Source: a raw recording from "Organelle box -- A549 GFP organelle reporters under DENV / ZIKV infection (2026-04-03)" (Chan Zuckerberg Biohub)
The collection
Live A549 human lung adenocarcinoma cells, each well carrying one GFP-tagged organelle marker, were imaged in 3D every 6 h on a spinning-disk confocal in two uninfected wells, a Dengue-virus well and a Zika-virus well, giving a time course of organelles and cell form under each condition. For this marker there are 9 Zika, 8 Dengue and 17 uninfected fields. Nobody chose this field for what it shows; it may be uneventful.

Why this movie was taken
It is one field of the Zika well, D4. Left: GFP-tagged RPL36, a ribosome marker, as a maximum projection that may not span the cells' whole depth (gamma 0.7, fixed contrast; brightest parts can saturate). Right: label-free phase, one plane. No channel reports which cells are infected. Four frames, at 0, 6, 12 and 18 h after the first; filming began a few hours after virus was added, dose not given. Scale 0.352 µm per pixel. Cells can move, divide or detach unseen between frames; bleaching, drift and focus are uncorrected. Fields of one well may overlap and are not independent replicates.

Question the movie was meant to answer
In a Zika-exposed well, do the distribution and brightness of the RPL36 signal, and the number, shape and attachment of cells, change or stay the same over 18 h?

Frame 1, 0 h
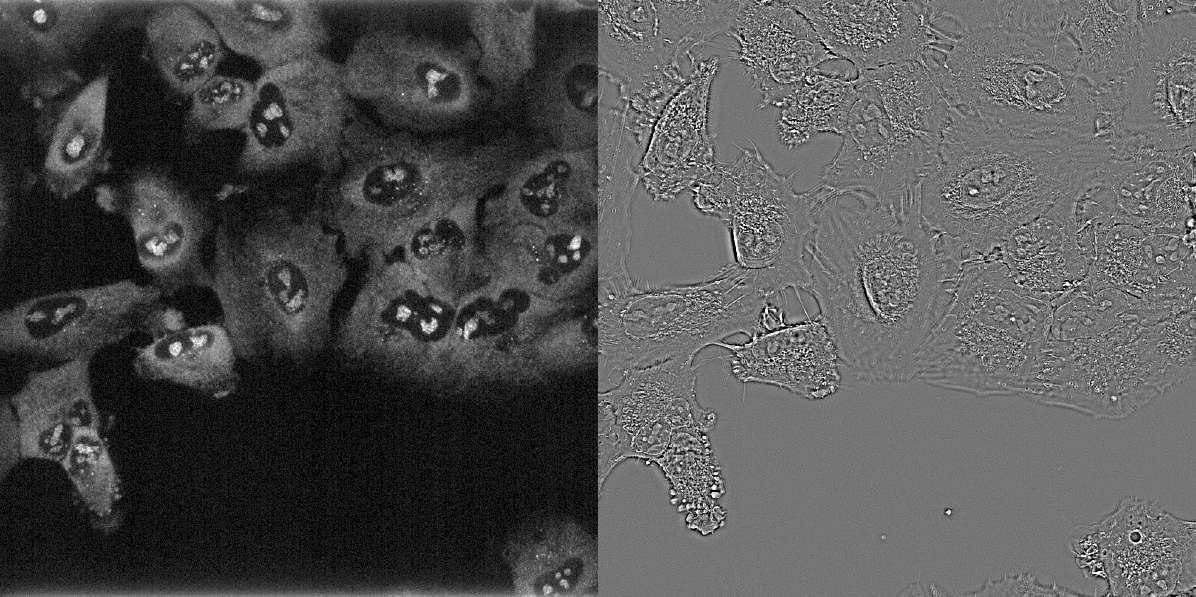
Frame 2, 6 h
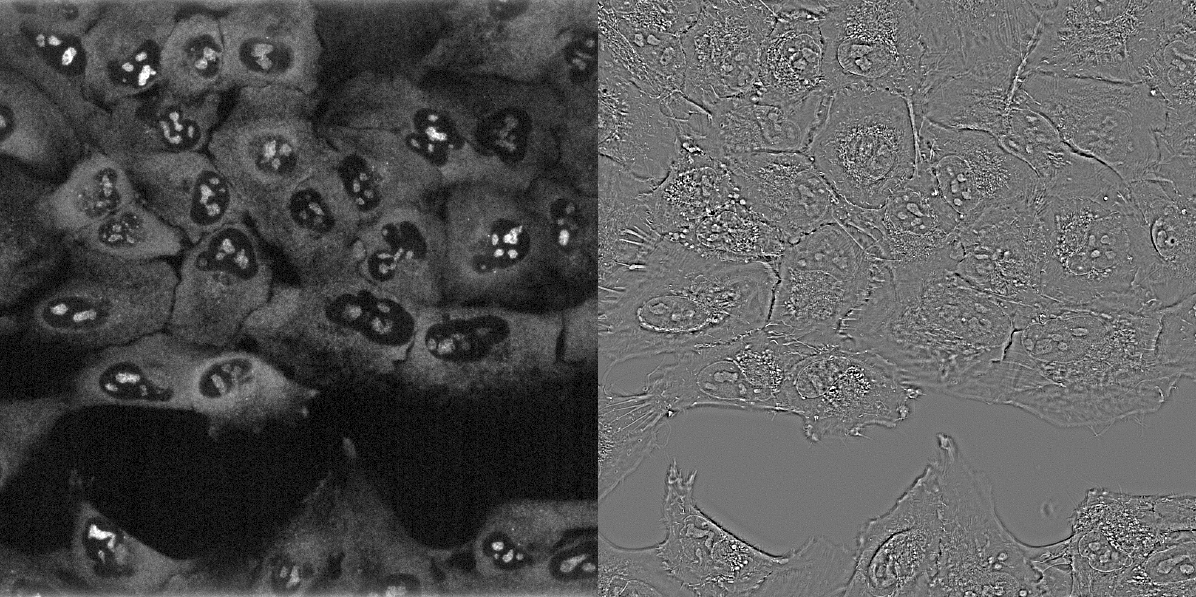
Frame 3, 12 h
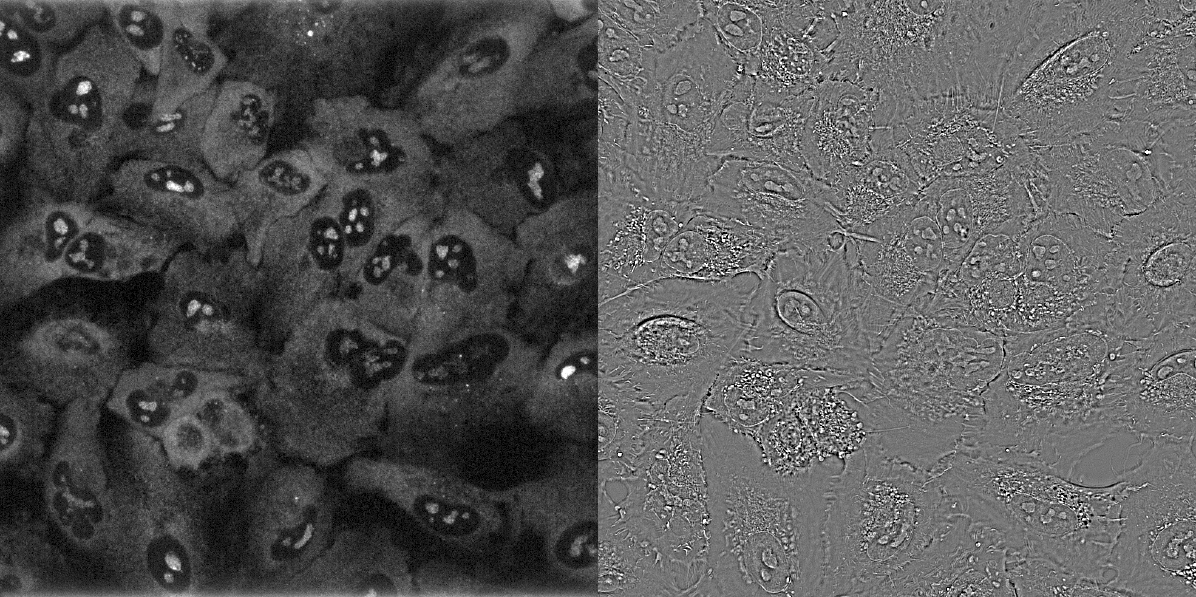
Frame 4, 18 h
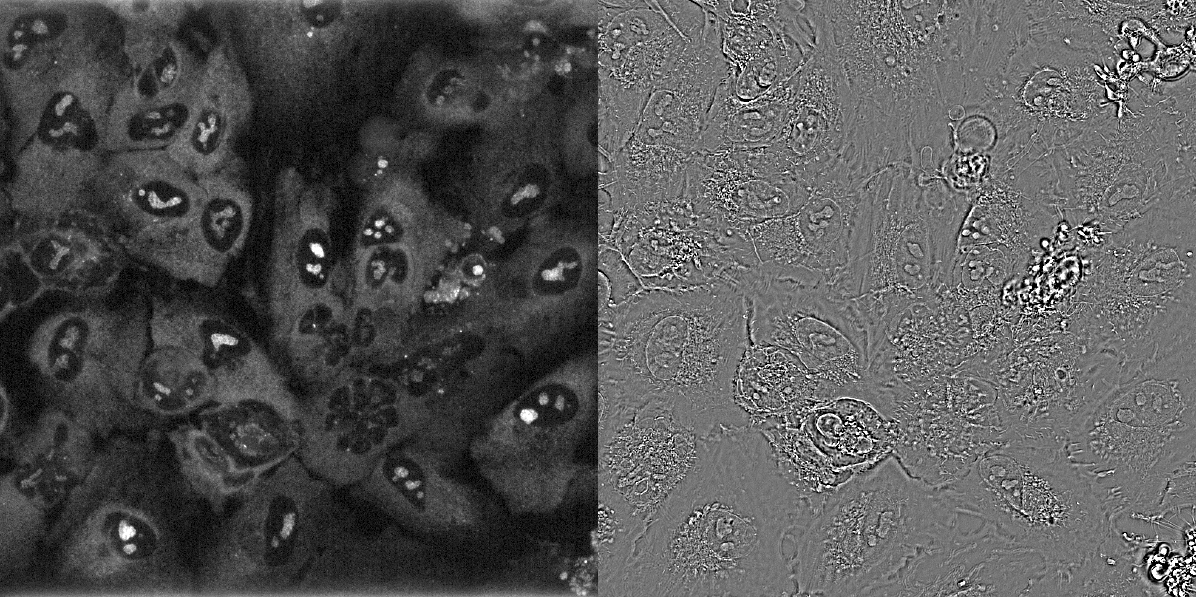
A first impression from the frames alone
A lobed nucleus probably becomes a rosette of about ten small lobes while its cell stays spread. The frames show large lobed nuclei here at 12 h, and at 18 h a flower-like ring of small, dark, RPL36-poor lobes with only faint nucleolar signal. The surrounding cytoplasm still carries RPL36 and the cell is not rounded or detached. Failed chromosome segregation followed by envelope reassembly around separate chromosome groups (mitotic slippage) is known to give multilobed or multimicronucleated cells, and Zika has been linked to mitotic catastrophe in neural progenitors. Deep lobulation of an interphase nucleus without mitosis is an alternative. Mitosis and the link between the two frames are inferred. Rosette-like nuclei were not seen in the three uninfected fields compared, but infection is unmarked.

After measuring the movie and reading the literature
Flower-shaped, many-lobed nuclei in Zika-exposed lung cells
In a Zika-exposed well, two of the three fields examined each contain one flat, attached lung cell whose nucleus looks like a flower of many lobes, and none was seen in three uninfected fields, but whether the virus caused it, and whether a failed division came first, is untested.

What cannot be tested comes first. No channel marks infection, DNA or microtubules, and frames are 6 h apart. Whether the rosette cell was infected, whether it went through mitosis, and whether it is certainly the lobed cell of 12 h remain open.

What is seen is a flower-like nucleus at 18 h: roughly ten dark lobes in a ring 25 µm across, in a flat, attached cell that still carries cytoplasmic RPL36. A neighbour just above is also fragmented. In a maximum projection, folds of cytoplasm over one nucleus could draw the bright spokes, so the lobes need not be separate.

A second radial rosette, with about three fragmented neighbours, appears in ZIKV_1 at 12 h. ZIKV_6 has fragments only. So rosettes occur in 2 of 3 Zika fields and 0 of 3 uninfected fields. Counting many-lobed or fragmented cells at 18 h gives about 7 of 72 in the Zika fields and 1 of 79 in the uninfected ones. The count is unblinded, comes from one Zika well, and A549 nuclei are often modestly lobed anyway. One Dengue field has a six-lobed nucleus.

The presumed precursor's nucleolar ratio fell from 12.0 through 8.2 and 6.5 to 3.2, and its neighbour's from 12.3 to 3.7. At first this looked like a special mark of the rosette. A wider measurement went against that: 26 of 73 nuclei in Zika fields but also 16 of 79 in uninfected fields lie below 4.5, 13 of them in one field, where about six look newly divided. Low nucleolar signal is thus not specific, and it is compatible with a recent mitosis.

The mechanism is accordingly undecided. The first reader's mitotic slippage is credible: Zika-infected neural progenitors acquire multilobed nuclei that a CDK inhibitor reduces, and slipped nuclei are soft and invaginated by microtubules. Interphase lobulation is equally credible: the nucleus was lobed from the start, and Zika deforms nuclei beside the microtubule centre and gathers replication vesicles there in A549 cells. I give each about 40%.

There is no source paper. The nearest work, PMC9093132, reports this phenotype as frequent in progenitors and much weaker in three non-neural lines. What remains new is at most the radial rosette in living A549 cells of a Zika-exposed well. Blind counts over all 34 fields, then DNA and tubulin imaging every few minutes followed by viral antigen and lamin staining, would settle it.

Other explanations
1. Interphase lobulation, about 40%. For: the presumed precursor was lobed from 0 h with its nucleolar ratio falling gradually, and its neighbour faded too without becoming a rosette; Zika bends nuclei beside the microtubule centre and clusters replication vesicles there in A549. Against: depends on an unproven frame link; no microtubule label.
2. Mitotic slippage or catastrophe, about 40%. For: 6 h gaps hide a mitosis; control nuclei that look newly divided also have low nucleolar ratios, 2.3-2.8; roscovitine reduces the phenotype in progenitors; slipped nuclei are soft and invaginated by microtubules. Against: fading appears to start before the rosette; those control nuclei are finely speckled, which the rosette is not.
3. Ordinary A549 irregularity or polyploidy unrelated to virus, about 30% as the cause (overlaps routes 1 and 2).
4. Overlapping cells, syncytium or vacuoles, about 10%: the lobes are the cell's only nucleus, DENV_6 vacuoles look different, and a boundary is visible in phase, but one plane and a projection cannot exclude overlap.
5. Apoptosis, under 10% at this frame: cell flat and attached.
6. Bleaching or focus alone: unlikely, bright nuclei lie in the same frame.
Projection: a maximum projection cannot easily invent dark lobes, which must be dark through the imaged depth, but cytoplasm above, below or folded into one nucleus could draw bright spokes, so ten separate lobes are not shown. Six-hour sampling could produce the apparent continuity.

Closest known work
Nearest, PMC9093132 (opened): Zika gives multilobed nuclei, micronuclei and bridges in human neural progenitors from 12 h, read as mitotic catastrophe and reduced by roscovitine. Same: many lobes after Zika, similar time. Differs: fixed cells; much weaker in U-2 OS, Vero and HEK293; A549 not among lines in the passages read. Left as new: at most, radial rosettes in living A549 cells of a Zika well, with infection unmarked.
PMC13672370 (opened): mitotic slippage yields soft nuclei invaginated by microtubules; no virus.
PMC8699624 (opened): Zika viroplasm bends the nucleus into a bean; not a rosette.
PMC13288479 (opened): Zika replication vesicles cluster at the organising centre in A549; no lobed nuclei in passages read.
PMC10766649 (opened): tubulin cage round the nucleus after Zika; no lobulation in passages read.
PMC5303270 (opened for search terms, no match): supernumerary centriolar foci after Zika.
PMC5709411 (abstract only): Zika capsid disrupts nucleoli in neural cells.
PMC5180086 (abstract only): mitotic abnormalities in infected progenitors.

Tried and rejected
Automatic lobe number and solidity: leaked into dim cytoplasm, and normal nuclei scored up to 11 peaks. Its nucleolar percentile missed bright nucleoli and was replaced by hand-placed regions. Nucleolar dimming as a Zika-specific sign: rejected after the wider count. Shuffled tiles: I had already seen the fields and wrote no scores down before unshuffling, so I do not use them as a test. DENV_6 vacuolated cells set aside. Only 8 of 34 fields could be seen (main, two Zika, two Dengue, three uninfected); further opening and searching were refused.

